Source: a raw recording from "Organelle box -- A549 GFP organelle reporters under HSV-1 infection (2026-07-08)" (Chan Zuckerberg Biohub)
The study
Live A549 human lung adenocarcinoma cells, each well carrying one GFP-tagged organelle marker, were left uninfected or given mCherry-tagged herpes simplex virus 1 (HSV-1) at MOI 3 and imaged every 3 h on a spinning-disk confocal. The collection pairs organelle, label-free, nuclear and virus signals across many fields.

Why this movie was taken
It is an uninfected control field (well D1), one of 18 for this marker, to compare with 32 infected fields; fields of one well may overlap. Top left: GFP-SEC61B (endoplasmic reticulum), a maximum projection that may not span the cells' whole depth. Top right: label-free phase, one plane. Bottom left: the virus's mCherry channel, one plane; no virus was added here. Bottom right: Hoechst (DNA), one plane. There are 7 frames, at 0, 3, 6, 9, 12, 15 and 18 h after virus was added to the infected wells; 0.351 µm per pixel, no printed clock or scale bar. Contrast is fixed; fluorescence has gamma 0.7 and may saturate. Bleaching, drift and focus are uncorrected. Cells can move, divide or detach unseen between frames. The field was not chosen for what it shows.

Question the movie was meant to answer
Without virus, do the ER marker, cell shape, cell number and nuclei change over 18 h, and if so, how?

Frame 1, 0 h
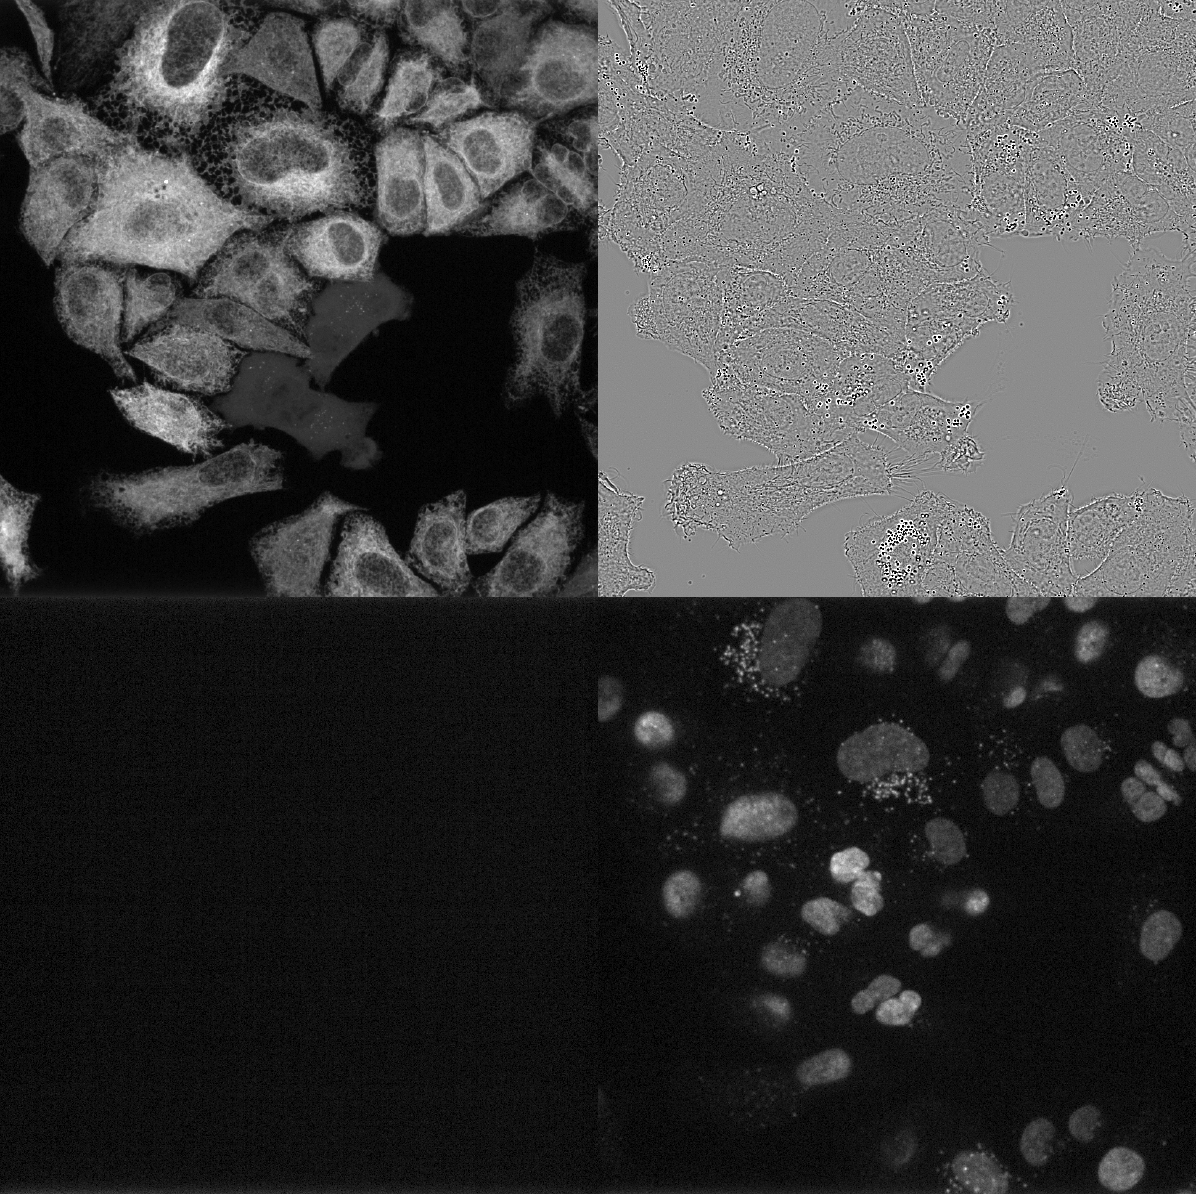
These are A549 lung adenocarcinoma cells, an epithelial line that grows as spreading, motile islands. SEC61B is a membrane subunit of the channel that passes new proteins into the endoplasmic reticulum (ER), so GFP-SEC61B marks ER membrane, including the outer nuclear envelope that is continuous with it. HSV-1 replicates in the nucleus and remodels host membranes; this uninfected well tests how much ER, shape, number and nuclei change without it.

At 0 h the cells are attached and well spread, bordering open substrate they could migrate or divide into. Most have an ordinary ER: a rim around the nucleus, dense membrane beside it and, in the largest, flattest cells, an open peripheral network. Marker level varies widely. A group at the island's edge, two visible bodies holding four nuclei, shows only weak, diffuse signal with a few puncta and no ER network, so these cells probably lack functional tagged protein, and the glow may be autofluorescence or free GFP.

Nuclei already differ in size, and some are paired, lobed or notched, so these features cannot by themselves indicate infection. Hoechst also marks granules beside the largest nuclei, possibly dye held in lysosomes. No condensed mitotic chromosomes are evident. The mCherry channel is dark, as expected without virus.

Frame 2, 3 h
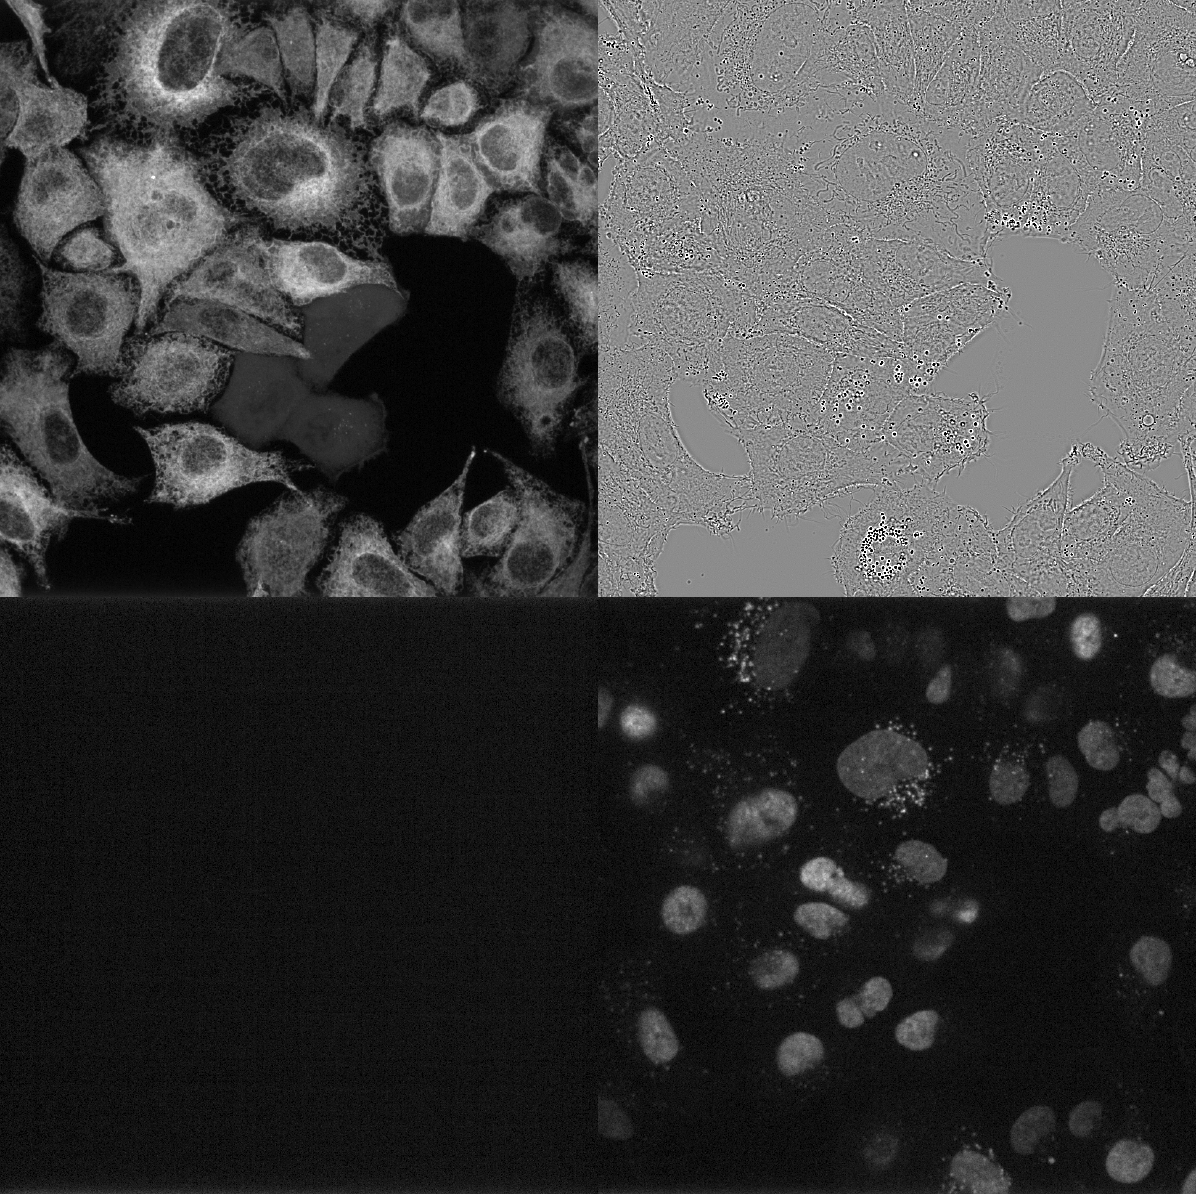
The uninfected cells mainly crawl and re-spread over these 3 h, and their ER is carried and reshaped with them. The elongated cell below the island seems to have migrated toward the open side its broad front faced, while the bright, compact cell above it has flattened and spread into the vacated space. That match is probable rather than certain across a 3 h gap. Its peripheral ER now opens into a visible network, probably because spreading thins the cytoplasm and microtubules draw tubules outward. Cells beside the large gap also advance, and some trail thin processes, as in actin-driven crawling. Open substrate falls from about 21% to 12% of the field.

Nuclear rims and open networks persist elsewhere. A small cell squeezed between neighbours has become more compact, but the cause is unclear. No condensed mitotic chromosomes are evident and mCherry stays dark.

In the weak-marker group a boundary now separates two cells in the lower body, while the upper body still holds two nuclei with no clear border between them. The group is therefore three or four cells with four nuclei, and has not divided.

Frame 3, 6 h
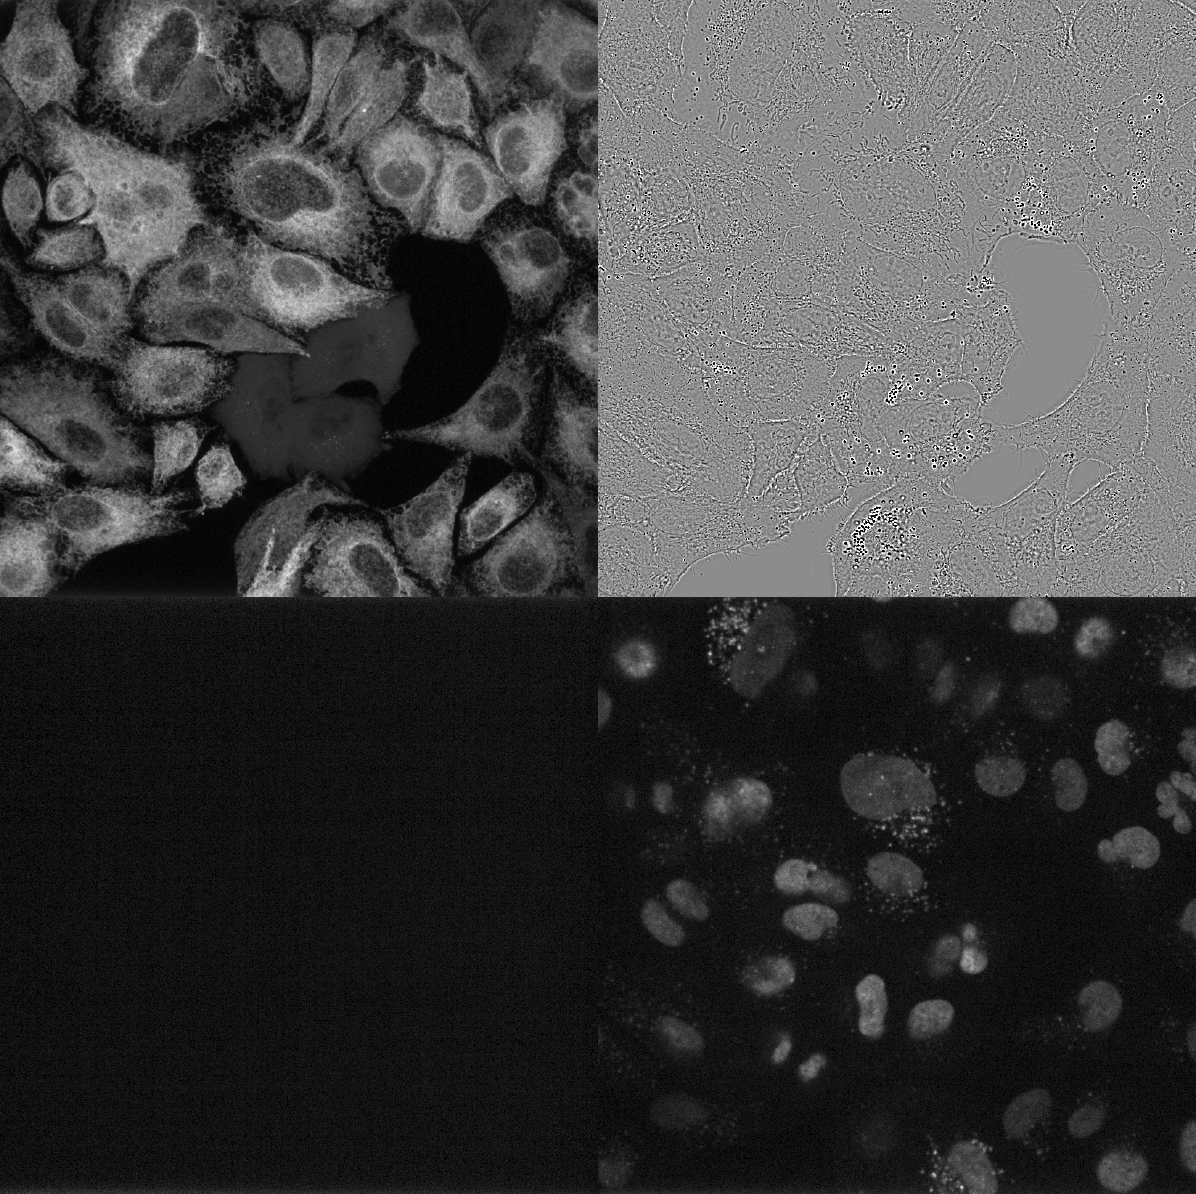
Uninfected cells are proliferating: three probably divided during this interval. The bright cell that had spread into the space below the island by 3 h has been replaced by two small cells with compact, Hoechst-bright nuclei. In the left of the island, two cells with single nuclei have given way to pairs, one pressed side by side along a fresh boundary, the other two rounded-up bodies parted by a clear gap. Mitosis takes about an hour in most human lines, so it could pass unseen between frames. The smallest, brightest nuclei probably left mitosis most recently and are still decondensing. The daughters already have ER, most with a visible nuclear outline, so tagged membrane is inherited and the envelope rebuilt within 3 h.

Migration continues to close open substrate. The broad cell at left fills the smaller gap, while the cell across the large gap reaches a tapered process to the weak-marker group, which has spread into a more continuous sheet but still shows no ER network. Peripheral networks persist in the large cells, and mCherry stays dark.

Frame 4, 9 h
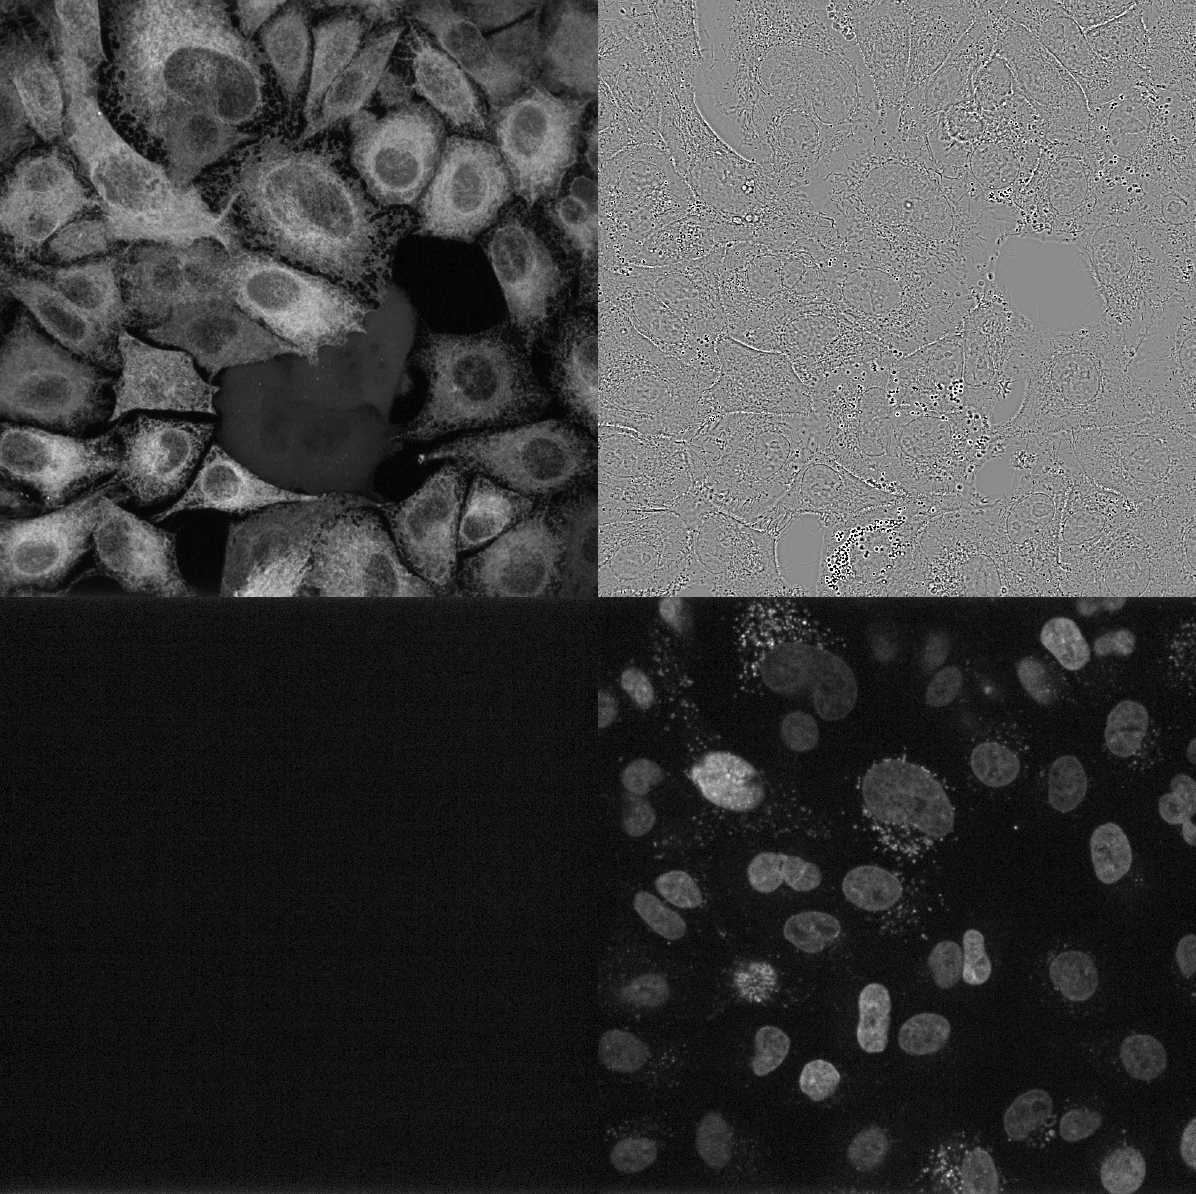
The daughters from the probable division below the island are entering interphase and crawling apart. Since 6 h their nuclei have enlarged about threefold in the focal plane, from roughly 45 to 150 µm², as chromatin decondenses and the envelope expands, and their ER now spreads into fine peripheral networks. The lower one extends a long process beneath the weak-marker group, probably by actin-driven protrusion.

At the left of the island the sisters that were parted by a clear gap seem to have rejoined: two nuclei now sit in one ER field with no visible border. Cytokinesis may have regressed, leaving a binucleate cell, though overlap or exchange of cells between frames is possible.

Two more cells may be in mitosis. Above the lower daughters, one cell's Hoechst signal has broken into coarse granules, its edges have pulled inward and its ER no longer outlines a clear nucleus; prophase fits best. Near the upper right, two adjoining refractile bodies have replaced a flat cell, with only spots of DNA in focus, perhaps a late mitotic pair.

Cells advance into the open substrate, halving the large gap and closing most of the lower one. The giant cell's nucleus, smoothly oval at 6 h, is now deeply indented without virus, possibly by folding or rotation. mCherry stays dark.

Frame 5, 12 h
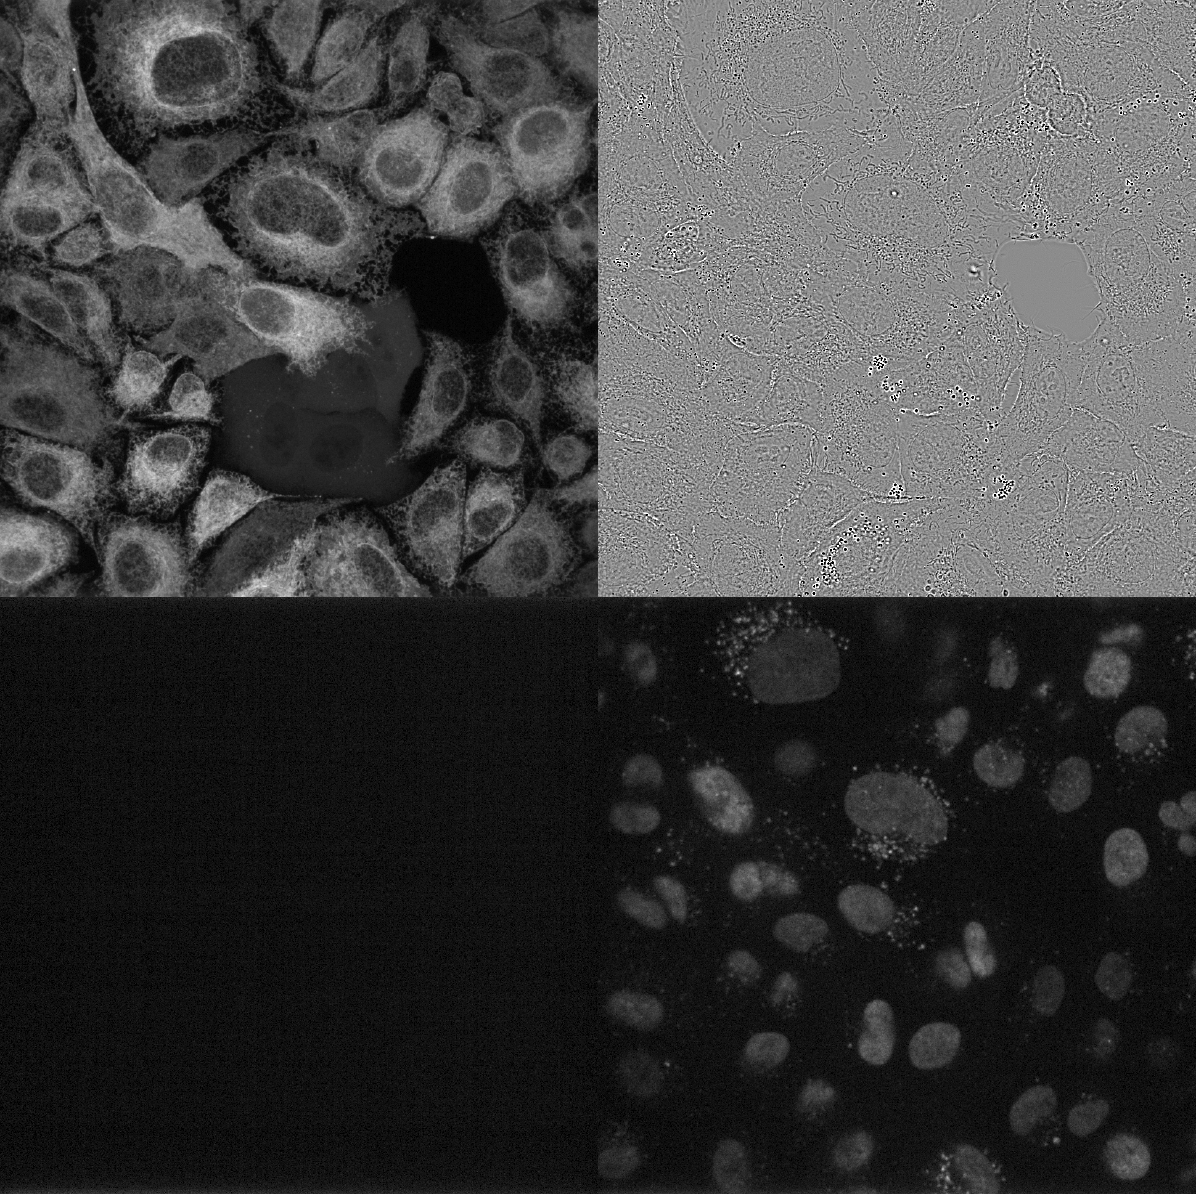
Division continues without virus, and the cell suspected of prophase at 9 h has probably completed it: two small cells with compact nuclei now occupy its place, which supports mitosis over other chromatin condensation. Right of the weak-marker group, two more single-nucleus cells have each given way to a pair, probably sisters already crawling apart. All these small cells have ER and a nuclear rim, so envelope reassembly is finished or nearly so. Where two refractile bodies adjoined at 9 h, two flat cells with nuclei now lie, as expected if they were late mitotic sisters. Hoechst looks softer and dimmer overall, probably from focus or bleaching, so it is a poor guide to decondensation.

The sisters that seemed to rejoin at the left still share one borderless ER field. Nuclear shape is also reversible. The giant cell's indented nucleus is smooth again, while the large cell below it again shows clearly the notch it had at 0–6 h, filled by dense ER and perhaps pressed in by the centrosomal region. Folding or rotation therefore fits better than nuclear breakdown.

Spreading neighbours have closed the lower gaps, but the large gap has barely shrunk. Near the upper right, a rounded, lobed body could be a dying cell or a late mitotic pair. mCherry stays dark.

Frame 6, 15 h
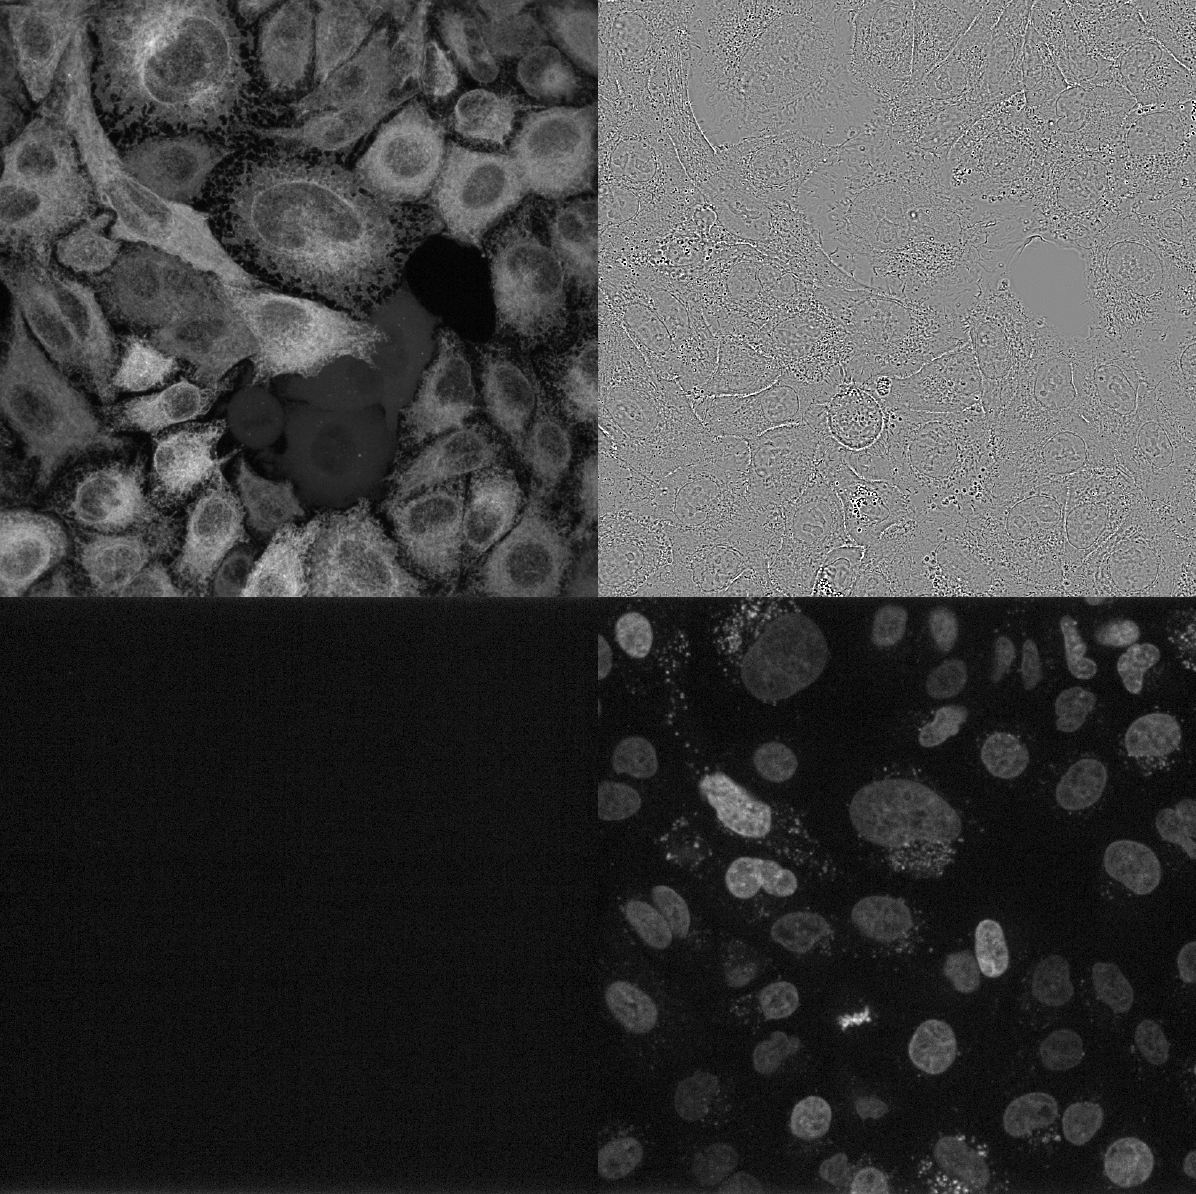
A weak-marker cell is now caught in mitosis, the clearest view of it so far in this uninfected field. Its flat 12 h shape has become a smooth sphere about 20 µm across, raised and refractile in phase, while its chromosomes have condensed into a ragged bright plate, fitting late prometaphase or metaphase. Cortical actomyosin and loosened adhesions probably drive the rounding, which reopens narrow gaps beside it. Weak marker evidently does not prevent entry into division. The group still has four sets of chromosomes, three in interphase nuclei and one in the plate.

Just below it, a broad cell with dim but networked ER has probably divided: two smaller cells with the same dim ER, each with a nucleus and a share of its refractile granules, now lie where one was. The lobed body near the upper right has been replaced by two small attached cells with nuclei, so a late mitotic pair now fits better than death. The two daughters beside the weak-marker group keep spreading.

The notch in the large cell's nucleus has mostly smoothed, with Hoechst granules clustered beside it. Crisper nuclei suggest focus caused most of the 12 h softness. The large gap narrows, and mCherry stays dark.

